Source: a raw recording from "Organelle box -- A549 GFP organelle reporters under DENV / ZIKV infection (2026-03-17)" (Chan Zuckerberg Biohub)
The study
Live A549 human lung adenocarcinoma cells, each well carrying one GFP-tagged organelle marker (NPM1, H2BC21, ACTB, SLC3A2 or G3BP1), are imaged in 3D every 6 h on a spinning-disk confocal. There are two uninfected wells, one Dengue well and one Zika well per marker.

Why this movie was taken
It is one field of the Dengue well C1, part of a collection allowing comparison of organelle markers with and without virus; it was not chosen for what it shows. Left: GFP-tagged NPM1, a nucleolus marker, as a maximum projection that may not span the cells' whole depth, shown with gamma 0.7; the brightest parts can saturate. Right: label-free phase reconstructed from brightfield, one plane. Five frames, at 0, 6, 12, 18 and 24 h after the first; filming began a few hours after virus was added, dose not given. 0.353 µm per pixel. No channel reports which cells are infected. Cells can move, divide or detach unseen between frames. Bleaching, drift and focus are uncorrected. Fields of one well may overlap and are not independent replicates.

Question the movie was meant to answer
In a well given Dengue virus, do the NPM1 signal, the nuclei or the cells change over 24 h, and if so how, compared with uninfected wells?

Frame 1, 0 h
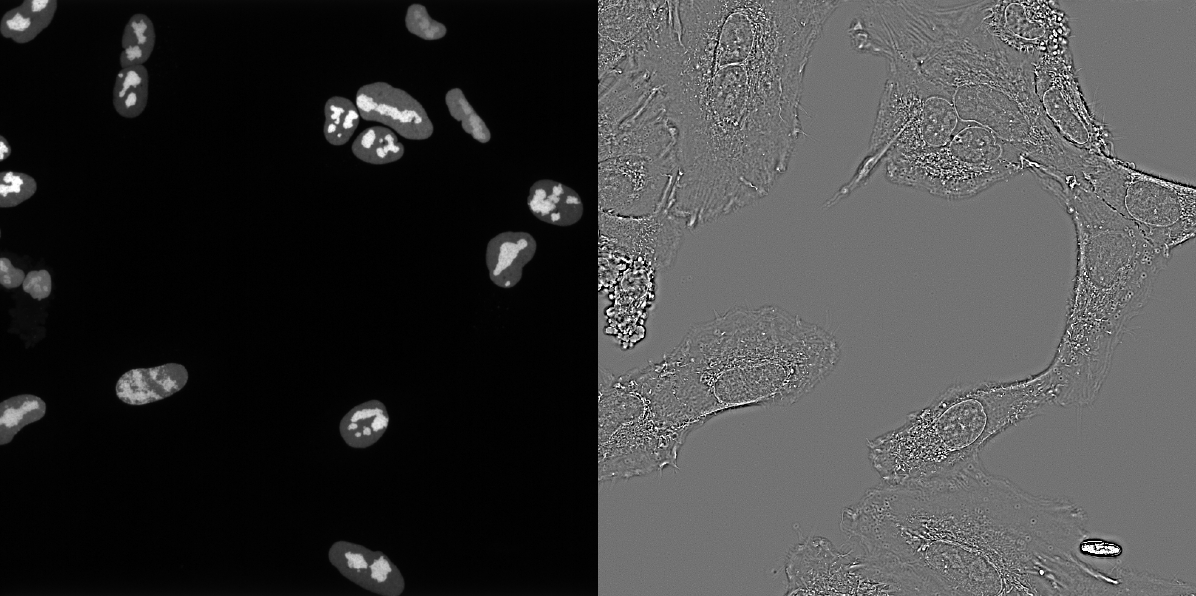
These A549 lung epithelial cells carry GFP-tagged NPM1, a protein that concentrates in the outer granular component of nucleoli, where ribosomal subunits are assembled. NPM1 binds rRNA and ribosomal proteins in a liquid-like condensate and exchanges with a dilute nucleoplasmic pool, so its distribution reflects ribosome production and nuclear stress. Dengue virus replicates on ER membranes in the cytoplasm, but in other studies its capsid protein reaches nucleoli and NS5 enters the nucleus [PMC11926096]. The experiment asks whether infection disturbs NPM1, the nuclei or the cells.

A few hours after virus addition, most cells look healthy: they are well spread with broad lamellae, and their nuclei hold bright, irregular nucleoli over a dimmer nucleoplasm. Two touching nuclei appear to share one cell, which is probably binucleate. The population is already uneven. One large elongated nucleus has NPM1 in a broad, mottled network; its size argues against a newly formed nucleus, so it may be approaching mitosis, when nucleoli disassemble, or be stressed. A contracted, granular cell at the left edge has two small, lumpy nuclei with weak nucleolar contrast and faint NPM1 in its cytoplasm. This pairing suggests a cell that has just divided and is still reimporting NPM1, although stress would also fit. Two other nuclei keep less NPM1 in their nucleoli, about half the usual level, while their nucleoplasm is slightly brighter than usual, so their NPM1 is less strongly held in nucleoli. At this early stage, and with no infection marker, none of these differences can be assigned to Dengue.

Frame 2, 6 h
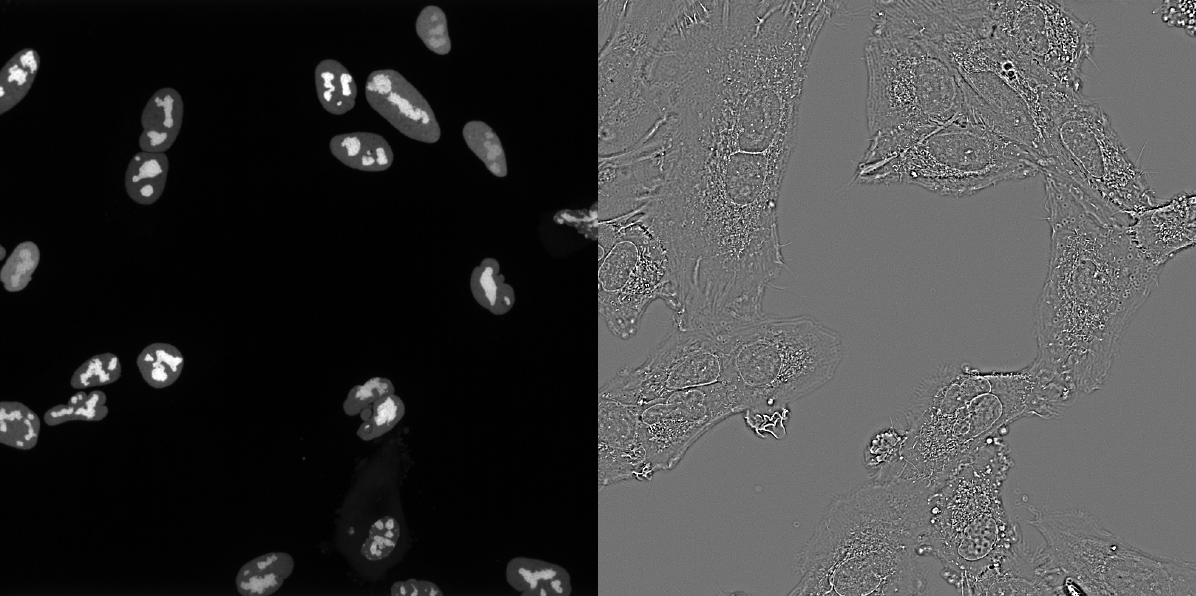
One nucleus below the central gap has changed shape: the smooth, single nucleus of the start is now two lobed pieces pressed together, with small rounded NPM1-containing bodies between them. Nuclear blebbing or a division with faulty chromosome segregation or failed cytokinesis would both fit, and 6 h is long enough to hide either. Most other cells keep their nucleoli intact, so this field shows no uniform NPM1 response to the Dengue inoculum. The paired nuclei still adjoin and keep similar nucleoli, and the trio has spread apart. The two nuclei with weak nucleolar enrichment remain so, which fits a stable difference between cells.

The cell that held the mottled nucleus still has its broad lamella, and its nucleus is now rounder, with compact NPM1 bodies and a similar amount of NPM1 overall. It has probably recondensed its nucleoli, although a division or migration is possible because a pair of similar nuclei has appeared behind it.

Two cells carry faint cytoplasmic NPM1. The lower one, with bubbly edges, has a small oval nucleus full of separate NPM1 bodies and a tiny NPM1-positive fragment outside it. This looks like early G1, when nucleoli are rebuilt and NPM1 is reimported, perhaps after an imperfect division. The contracted cell at the right edge has a distorted nucleus with speckled, stranded NPM1, so mitotic exit and nuclear damage both remain possible. At the left edge, where the small paired nuclei lay, a spread cell now has a larger nucleus and no visible haze, as expected if that cell had recently divided.

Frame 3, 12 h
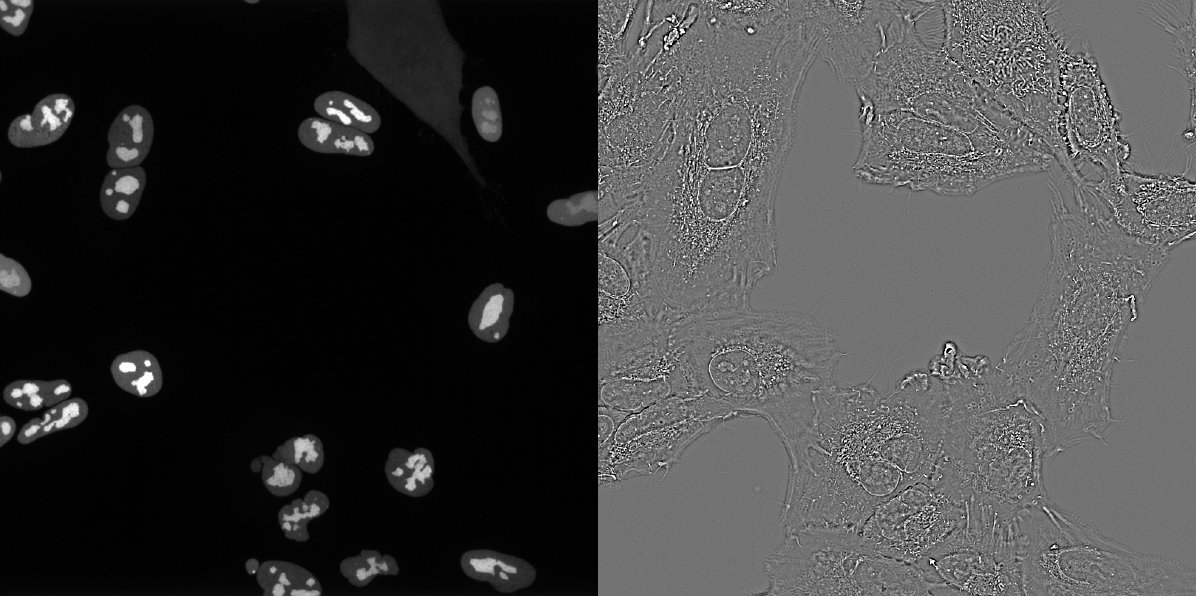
One cell near the top has lost its nuclear NPM1 compartment: dim GFP now fills its cytoplasm evenly and no nucleolus or nuclear outline stands out, only a slightly darker, irregular central area. Its nuclear envelope has probably broken down for mitosis, which releases NPM1 into the cytoplasm while the chromosomes exclude much of it. The GFP is retained, so the plasma membrane is intact, but A549 cells usually round up in mitosis and this one stays spread over at least 1,400 µm². A mitosis without rounding is the best fit; a severe nuclear rupture is less likely because rupture alone need not dissolve nucleoli. The large elongated nucleus nearby is gone and is the likely source, because the neighbouring nuclei with weak nucleolar NPM1 hold too little to supply this signal.

Most other cells keep sharp nucleoli. In the lower paired nucleus, a bud on the main nucleolus appears to have become a separate body, and the round nucleus has its NPM1 in more separate, smoother bodies, consistent with ordinary condensate remodelling.

The lower hazy cell of 6 h no longer shows cytoplasmic NPM1. A lobed nucleus of similar size and NPM1 content lies near its place, so it probably completed reimport instead of dying. The distorted right-edge cell cannot be followed. The two-lobed nucleus with small bodies has probably shifted downward with its cell and keeps a satellite, and another lower nucleus has a separate NPM1-containing satellite. These are probably micronuclei or blebs, and nothing ties them to Dengue.

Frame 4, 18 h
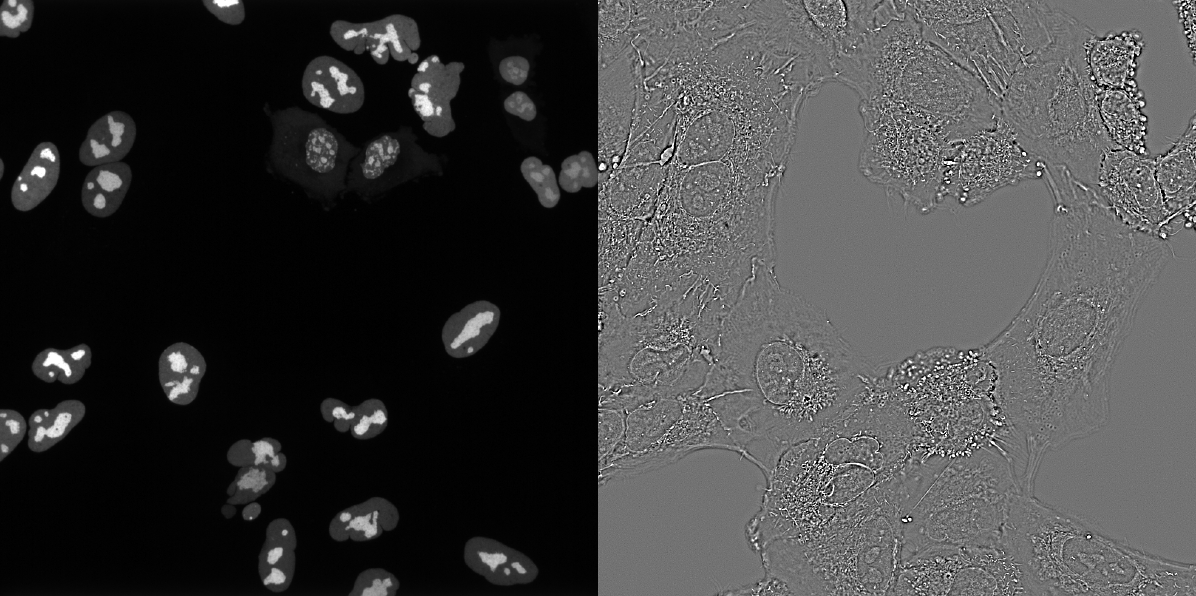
Several cells are probably leaving mitosis, so division continues in this Dengue well. Near the top, two adjacent cells have small, similar oval nuclei filled with many little NPM1 bodies, while faint NPM1 remains in their cytoplasm. This fits early G1 sisters: prenucleolar bodies form and fuse into nucleoli as NPM1 is reimported. Only one of the two neighbouring nuclei of 12 h remains beside them, so the other was probably their parent. Beside the upper right gap, two small cells with bubbly edges and weakly enriched nucleoli are probably another sister pair, perhaps from the similar cell there earlier.

The spread cell with diffuse NPM1 is gone. Two strongly lobed nuclei with bright nucleoli now lie near its place. They could be products of an abnormal mitosis, but each is about 360 µm², far larger than the roughly 130 µm² nuclei of the early G1 sisters and almost as large as the likely parent at 6 h. A simple division into two halves therefore fits poorly, and at least one may have moved in.

Elsewhere nucleoli stay sharp, including in the paired nuclei at left. The lower two-lobed nucleus persists, now with two separate satellites beside it, one carrying its own NPM1 spot, so these bodies are lasting structures. None of this identifies a Dengue effect.

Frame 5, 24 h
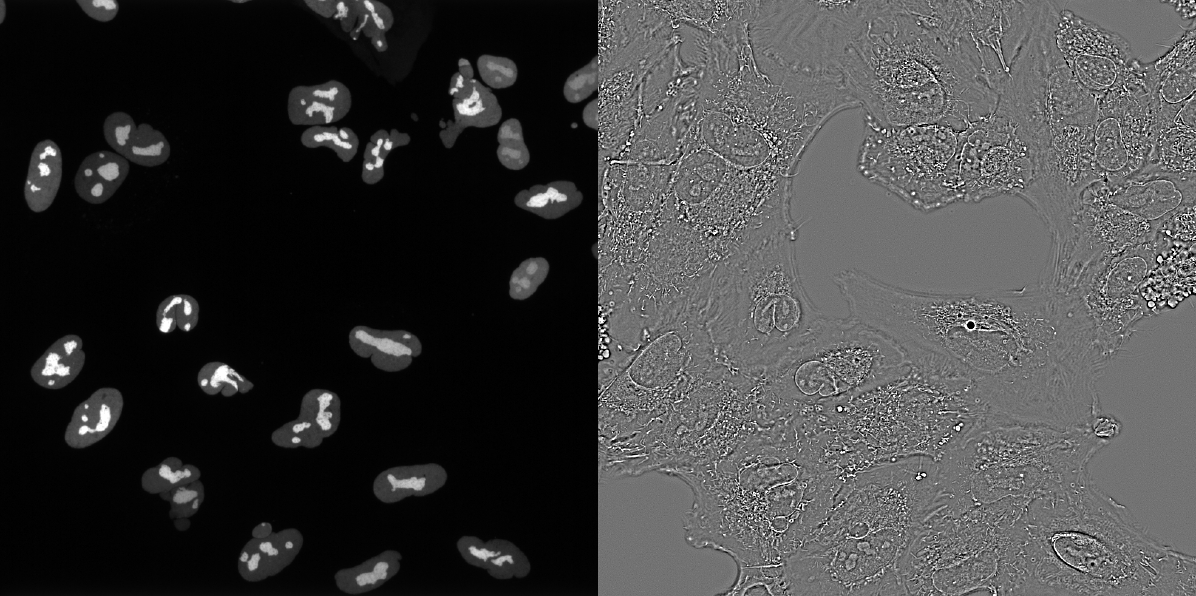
The likely early G1 sisters finished rebuilding their nucleoli. Where two nuclei were filled with tiny NPM1 bodies, two adjacent cells now have a few elongated nucleoli and no visible cytoplasmic NPM1, as expected if prenucleolar bodies fused and reimport finished. The weakly enriched pair near the upper right has also spread and lost its cytoplasmic haze, supporting recent division.

Another cell, at the top edge, now has NPM1 through its cytoplasm around a lobed, fragmented nucleus with bright nucleoli. It may be one of the lobed nuclei from 18 h whose envelope has leaked, or a cell leaving an abnormal mitosis. The other strongly lobed nucleus near the top has small NPM1-positive fragments beside it, and satellites persist below, suggesting chromosome missegregation or nuclear blebbing. The upper of the paired nuclei at left has become deeply cleft.

Cells advance into the central gap. The cell with the bar-shaped nucleolus has probably moved about 30 µm with them; its nucleus is notched, as it was at the start, perhaps deformed by cytoskeletal forces. Two small, deeply cleft nuclei with very bright NPM1 lie on either side of a single larger nucleus's former place. They are similar to each other in size and NPM1 content, so they are probably its daughters.

A granular, vesiculated cell at the right edge may be dying or near division, since newly divided cells here also look granular and its nucleus is mostly out of view.

Over 24 h most nucleoli stay sharp. Nuclear lobing has increased in this field, but it also appears in uninfected fields, so it is not specific to Dengue.

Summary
NPM1 condenses with rRNA and ribosomal proteins in the nucleolar granular component, so sharp NPM1 bodies indicate intact nucleoli, while dispersal accompanies mitosis or severe nuclear stress. At 0 h most A549 cells were spread, with irregular, well-defined nucleoli; a mottled nucleus and a granular, probably newly divided cell stood out. Most nucleoli stayed sharp through 24 h while their shapes changed.

Cells kept dividing. A cell at 6 h and a sister pair at 18 h held many small NPM1 bodies and faint cytoplasmic NPM1; by 24 h the pair had a few larger nucleoli and no haze, as in early G1. A spread cell with evenly diffuse NPM1 at 12 h was probably mitotic without rounding, and was not identifiable afterwards. Visible nuclei rose from roughly 18 to 28, through division, migration or both, and bare substrate fell from about 43% to 15% of the field. From 6 h one lower nucleus was two-lobed with satellites, and lobing became commoner. At 24 h a top-edge cell had cytoplasmic NPM1 around a fragmented nucleus.

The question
Partly: nucleolar NPM1 showed no uniform loss, dispersal or redistribution (0–24 h), and nucleoli did not lose contrast against the nucleoplasm. The early G1 pattern and weakly enriched nuclei also occur in uninfected fields, and uninfected fields fill in to a similar extent, so there is no sign of widespread death. Nuclear lobing is the possible difference. In an automated outline score, lobed or indented nuclei went from 14% (of 37) at 0 h to 41% (of 64) at 24 h in three fields of this Dengue well, and from 16% (of 45) to 26% (of 82) in three uninfected fields from two wells. The exact values depend on the cut-off, touching nuclei can be misscored, and fields may overlap. With one Dengue well and no infection marker, this is a lead and not a demonstrated Dengue effect.

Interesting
1. *Diffuse NPM1 without rounding.* The 12 h cell stayed spread over at least 1,400 µm², and another field of this well has two angular, diffuse cells at 24 h. The two fully diffuse cells examined in uninfected fields were rounded with retraction fibres. A large nucleus at 6 h probably became the 12 h cell; whether it gave the lobed nuclei at 18 h is doubtful, as they are very large. In other work, cells that cannot round have spindle and division defects [PMC7423972]. The counts are tiny, so confidence is low. Imaging every 5–10 minutes with chromatin and lamin markers, with and without virus, would test it.

2. *Satellite bodies persist.* A lower two-lobed nucleus probably keeps small NPM1-containing bodies beside it from 6 to 24 h, and a second nucleus nearby has one from 12 h. Persistence is fairly clear; whether they are micronuclei or attached blebs is not. DNA, lamin and centromere staining would separate these, and cGAS staining would show whether any have ruptured.

3. *Weak nucleolar enrichment may be inherited.* Nuclei near the upper right have nucleoli about half as bright as usual over a slightly brighter nucleoplasm, and seem to go from two at 12 h to two pairs at 18 h. A lower reporter level alone should not brighten the nucleoplasm, so NPM1 retention or nucleolar activity may differ between lineages. Confidence is moderate; uninfected fields have such nuclei too. Lineage tracking, sequencing the tagged alleles and measuring rRNA synthesis would test it.

